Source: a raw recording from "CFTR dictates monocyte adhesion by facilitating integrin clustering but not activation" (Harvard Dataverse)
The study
The authors ask how CFTR, the channel mutated in cystic fibrosis, affects monocyte adhesion and the integrins involved. Flow-chamber recordings were made on three experiment days, with or without the chemokine CCL2 and with 0, 10 or 50 µM CFTR inhibitor.

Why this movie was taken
It is one of many fields recorded to compare cell behaviour under flow between these conditions. Here monocytes (source not recorded for this assay; human blood monocytes elsewhere in the study) have CCL2 and 50 µM inhibitor (compound and timing not recorded). The paper describes a chamber coated with P-selectin and ICAM-1. Transmitted light with DIC-like relief, single panel, no fluorescence; integrins are not labelled. Flow runs right to left (inferred). A dark band at an edge appears to be the channel wall. 512 x 512 px, about 0.97 µm per pixel (inferred); 30 raw frames, 0.1 s apart (inferred), 0 to 2.9 s; fixed contrast, no registration. 'Adherence' names the assay, not each cell's behaviour. Shear stress and time since flow began are unknown; nothing is recorded as added during the movie.

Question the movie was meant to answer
Over about 3 s of flow, which cells stay in place, which move, and how?

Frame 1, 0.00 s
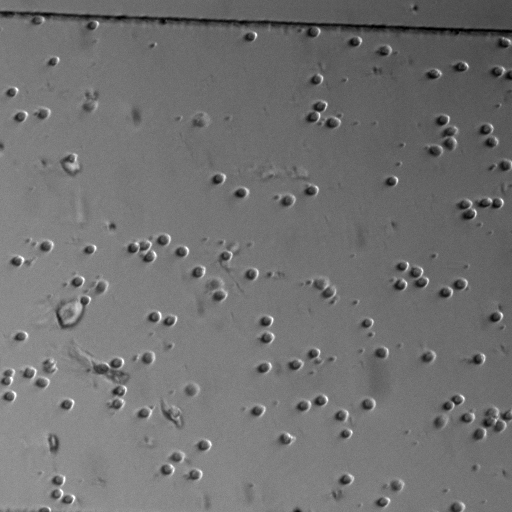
The system is a stripped-down vessel wall: monocytes carried over a floor coated, according to the paper, with P-selectin and ICAM-1. In other work, PSGL-1 on the monocyte forms short-lived bonds with P-selectin, so the cell rolls as bonds break at its rear and form at its front. CCL2 acting through CCR2 then switches β2 integrins such as LFA-1 and Mac-1 toward high affinity, and their grip on ICAM-1 can arrest the cell against drag. Here CCL2 is present while CFTR is inhibited, so the test is whether cells without normal CFTR activity hold, roll or let go.

About a hundred monocytes already populate the floor, singly and in small clusters. Most are compact, round and sharply focused, so they lie at or near the substrate and have not flattened; the clusters may reflect capture beside bound neighbours, or chance. A few blurred round cells probably sit higher, either passing in the stream or resting on others. A few large, irregular bodies could be spread cells or remnants, and the small particles may be platelets or debris. Roundness fits both rolling and recent arrest, and one frame cannot separate these, nor show integrin state; displacement over the next seconds will.

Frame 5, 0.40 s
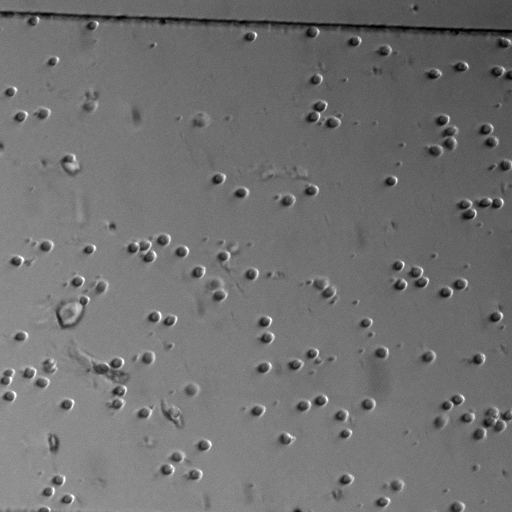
Most monocytes hold against the flow, while a small minority creeps downstream, so this population already mixes firmly held and weakly held cells. The holders shift by less than about 0.2 µm in 0.4 s. Several cells advance about 1-3 µm, and one beside the upper channel wall slides about 4 µm. One cell in a group of four slips about 4 µm, mostly in one step before nearly pausing, while its three neighbours stay put. The fastest breaks away from a trio near the lower channel edge, travelling about 8 µm, more than half of it in the first 0.1 s (nearly 50 µm/s) before slowing.

A faint dark body also streaks the length of the field at about 3 mm/s, entering by 0.3 s. It is probably a cell carried freely in the stream, and its path confirms the flow direction. The creepers are slower by two orders of magnitude or more, so they are retarded by transient bonds, probably P-selectin-PSGL-1, rather than freely transported. Rotation is not resolved, however. The stationary majority probably has stronger or more numerous bonds, perhaps β2 integrin-ICAM-1, but such a brief hold cannot distinguish arrest from a pause between rolling steps. CFTR's role needs comparison with other conditions.

The blurred round cells stay in place, so they too are held.

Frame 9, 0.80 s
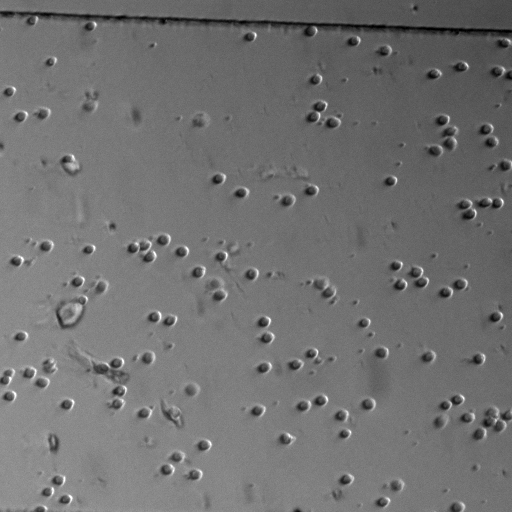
The weakly held monocytes keep creeping downstream while most of the population stays fixed, so the contrast between firm and weak adhesion persists to 0.8 s. The slipper in the group of four resumes after its pause and gains about 2 µm, while its three neighbours remain anchored. That stop-and-go progress suits repeated breakage and renewal of a few bonds, probably P-selectin–PSGL-1, although rotation remains unresolved.

About a dozen cells creep some 1-2 µm (roughly 3-5 µm/s) beside stationary ones. The monocyte that broke from the trio nearly stops, gaining less than 1 µm, so its burst was brief and new bonds probably caught it. A different cell, against the lower channel edge, now moves farthest, about 3 µm, mostly in the last 0.2 s. Many creepers look smaller than the firmest cells, perhaps because they have less contact area or belong to another subset; some small cells also hold.

The freely carried body leaves the field by about 0.5 s without being captured, and I see no clear new capture or detachment. The longer hold makes integrin-supported arrest more plausible for the majority, but does not prove it.

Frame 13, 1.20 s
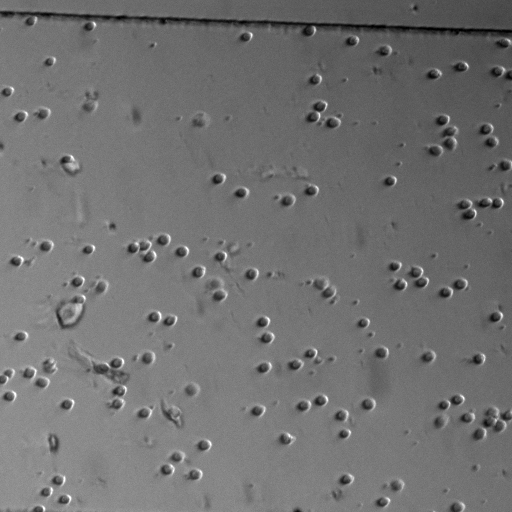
The mobile monocytes keep slipping at unequal and changing speeds while most cells hold, so differences in bonding probably shape the movement more than flow alone. One monocyte near the upper channel wall, which had held until now, advances about 4 µm (roughly 10 µm/s), mostly in the second half of the interval, whereas neighbours along that wall shift only about 1-1.5 µm. The cell against the lower edge has slowed to about 2 µm, and the earlier burster from the trio gains only about 1 µm. Such uneven progress fits bond turnover, probably P-selectin–PSGL-1, but local differences in drag or coating could contribute.

A small monocyte touching the large angular body slides about 3 µm downstream, passing onto its margin while the body stays put. Contact with a fixed neighbour therefore does not by itself arrest a cell.

About a dozen others creep roughly 1-2 µm. I see no clear capture or detachment, so the holding majority has now persisted for 1.2 s, consistent with firm adhesion but not specific to integrins.

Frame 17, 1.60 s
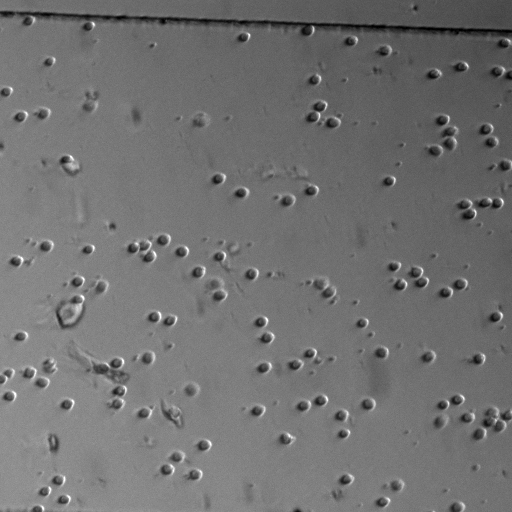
The mobile monocytes are in a slow phase: they still creep downstream, but none repeats the earlier bursts. The farthest-moving, near the upper channel wall, gain only about 2 µm (roughly 5 µm/s), and those by the lower edge about 1-2 µm. This could mean that more bonds now share the load, or just chance pauses in stop-and-go movement; a small dip in flow could also slow several cells together.

In a vertical pair in mid-channel, the upper monocyte slips about 1.5 µm in small steps while the cell just beside it holds. Drag should be similar on both, which favours a difference in bond number or strength, although patchy coating remains possible.

The small monocyte on the angular body also slows, to about 1.5 µm, still in contact; friction or weak bonds there may retard it without arresting it. I see no clear capture or detachment, and most cells have now held for 1.6 s with CFTR inhibitor present.

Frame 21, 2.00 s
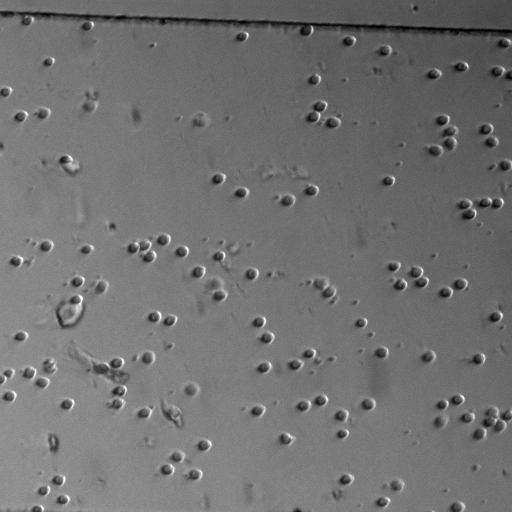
The slow phase continues. The same minority keeps creeping while most monocytes hold, which suggests a lasting difference between cells or their patches of coating rather than only chance pauses. The farthest-moving gain only about 2 µm (roughly 5 µm/s), a fifth of a cell diameter: one near the upper channel wall, and the upper cell of the mid-channel vertical pair, which advances gradually while its partner stays fixed. That pair has behaved differently since the start, the upper cell slipping about 7 µm in all, which strengthens the case that local bonding, more than flow, sets who moves.

Progress is not equally smooth in every creeper. A small lone monocyte left of mid-channel barely shifts at first, then takes a step of about 1 µm at the end, as expected if a few load-bearing bonds, probably P-selectin–PSGL-1, break and others catch the cell. The small monocyte on the angular body still slides, by about 1.5–2 µm, without arresting.

I see no clear capture, detachment or spreading, so neither group visibly changes state over this interval.

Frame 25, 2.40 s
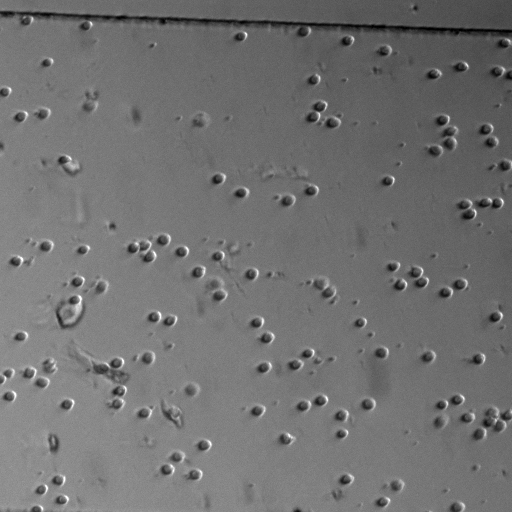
The same weakly held minority keeps giving way while most monocytes hold, but individual creepers again speed up and slow down independently. A small lone monocyte left of mid-channel advances about 3.5 µm (roughly 9 µm/s), with its larger steps at the start and end of the interval and a slower stretch between, while a cluster just upstream stays fixed. The earlier burster near the lower edge stirs again, gaining about 2 µm. One cell touching the upper wall gains 2-3 µm, yet others along that wall move only about 0.5-1.5 µm. This lack of synchrony argues against a shared change in flow and fits local bond turnover, probably P-selectin–PSGL-1, though rotation is still unresolved.

The upper cell of the mid-channel vertical pair slips about 2 µm past its fixed partner, extending their contrast to 2.4 s. The small monocyte on the angular body slows to about 1 µm, but has not clearly arrested.

I see no clear capture or detachment. The majority has now held for 2.4 s, consistent with firm adhesion persisting with the CFTR inhibitor present; the inhibitor's effect cannot be judged from this field alone.

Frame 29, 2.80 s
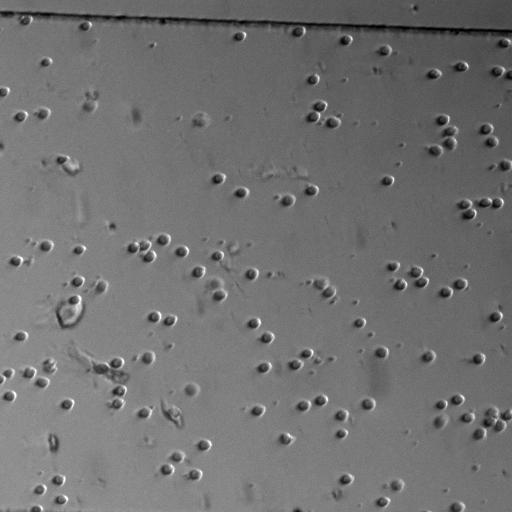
The mobile monocytes enter another uneven burst while most cells still hold, so stop-and-go movement persists to the end. The cell touching the upper wall gains about 5 µm (roughly 13 µm/s), its neighbours only about 0.5-1.5 µm. It speeds up as it edges about half a micrometre away from the wall, so contact there may have been retarding it. The lone small monocyte left of mid-channel gains about 4 µm, fastest at the start, whereas the upper cell of the vertical pair advances about 3 µm, mostly early, past its still-fixed partner. These three surge in the same first 0.1 s, which could be chance or a small pulse in flow, but most other creepers do not join them. Local bond turnover, probably P-selectin–PSGL-1, therefore remains the better explanation. Rotation remains unresolved.

A dark monocyte against a pale body slides about 1.5 µm along it while the body stays put. The small monocyte on the angular body moves only about 0.3 µm, slowing towards a stop; whether this is arrest or a pause is unclear.

I see no clear capture or detachment. After 2.8 s, firm adhesion best explains the holding majority, but which integrin holds it, and whether CFTR inhibition shifts the balance, cannot be judged here.

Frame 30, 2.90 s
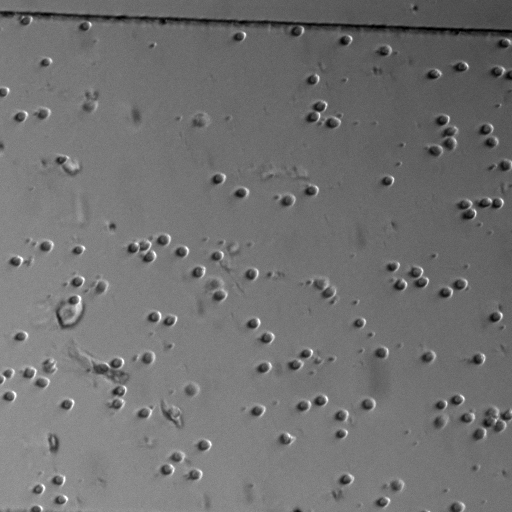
The balance between holding and slipping monocytes does not visibly change in this last 0.1 s. The cell beside the upper channel wall gains about 1.3 µm, continuing its burst at roughly 13 µm/s. The monocyte that broke from the trio near the lower edge at the start jumps about as far, so a cell that had nearly stopped can slip quickly again. Other creepers shift by about 0.7 µm or less, too little to assign a step. The small monocyte on the angular body stays in place, extending its slowdown, but 0.1 s cannot separate arrest from a pause.

Across 2.9 s, most monocytes hold under CCL2 with CFTR inhibitor, while a minority moves downstream in unequal, stop-and-go steps. The creepers probably rely on a few short-lived P-selectin–PSGL-1 bonds, and the holders on more or stronger bonds, plausibly β2 integrin–ICAM-1. Neither bond type is seen directly, and rolling cannot be told from sliding. Whether inhibition raised the slipping fraction needs matched fields without inhibitor.

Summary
Selectin bonds let a monocyte move slowly against drag; chemokine-activated β2 integrins can then arrest it. From 0 to 2.9 s, most of about 110 monocytes hold to within about 0.3 µm, while roughly a fifth creep downstream by more than about 3 µm. One cell near the lower edge breaks from a trio at nearly 50 µm/s in the first 0.1 s, almost stops from 0.4 to 1.1 s, then moves on, covering about 18 µm in all. One cell in a group of four slips mainly before 0.8 s, then slows almost to a stop. A monocyte near the upper wall holds until 0.7–0.8 s, then slips. The upper cell of a vertical pair slips throughout beside its fixed partner, and late on it surges with the wall-touching cell. Overall the bursts are no more synchronised than chance, so they probably reflect turnover of a few P-selectin–PSGL-1 bonds, while the holders' grip plausibly involves β2 integrin–ICAM-1. No clear capture or detachment occurred, and bonds were not seen.

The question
The movie partly answers it. Comparing 0.00 with 2.90 s shows that most monocytes stay, singly or in clusters, while about 23 move downstream, 3.5–18 µm, averaging about 1–6 µm/s. A body streaking past at about 3 mm/s (0.3–0.5 s) confirms the flow direction and shows how strongly the creepers are retarded. Frames at 0.80, 1.60 and 2.40 s show how they move: unevenly, on the surface, often beside fixed neighbours. Rolling cannot be separated from sliding because rotation is unresolved. Holding for 2.9 s fits firm adhesion but cannot exclude longer pauses. By one uniform count, about 16% slip here, 2% and 5% in two other fields with the same treatment, and 40–45% in three fields without CCL2, two with inhibitor and one without. That suggests CCL2 favours holding even with inhibitor present, but fields vary, and no CCL2 field without inhibitor was compared. CFTR's effect and the integrin involved stay open. In cystic fibrosis monocytes, defective integrin clustering is reported to weaken adhesion even when integrin activation is normal (PMC13685610); this movie reports neither step.

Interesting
Creepers are smaller than holders, about 10.4 against 11.7 µm across, but not rounder. They may have less contact area, be less activated, or be another subset or contaminating leukocyte. Confident of the trend, not the cause. Test: measure diameter against speed across fields, then stain for CD14, CD16 and lymphocyte markers.

Five of about seven monocytes beside the upper wall move, a higher share than elsewhere, and so do the three nearest the visible stretch of lower wall, though cells farther along that edge hold. Shear usually falls near a side wall, so weaker local coating is a possible explanation. Low confidence, given so few cells. Test: map fluorescent P-selectin and ICAM-1 and use bead velocities to map flow.

Holding can give way. One near-wall monocyte stays put until about 0.8 s, then moves about 10 µm; a small lone cell creeps less than 2 µm by 1.8 s, then gains about 9 µm. Load-bearing bonds may have failed, so brief arrest criteria could misclassify cells. Confident of the switch, unsure of the mechanism. Test: record for minutes, with P-selectin- or β2-blocking antibodies.

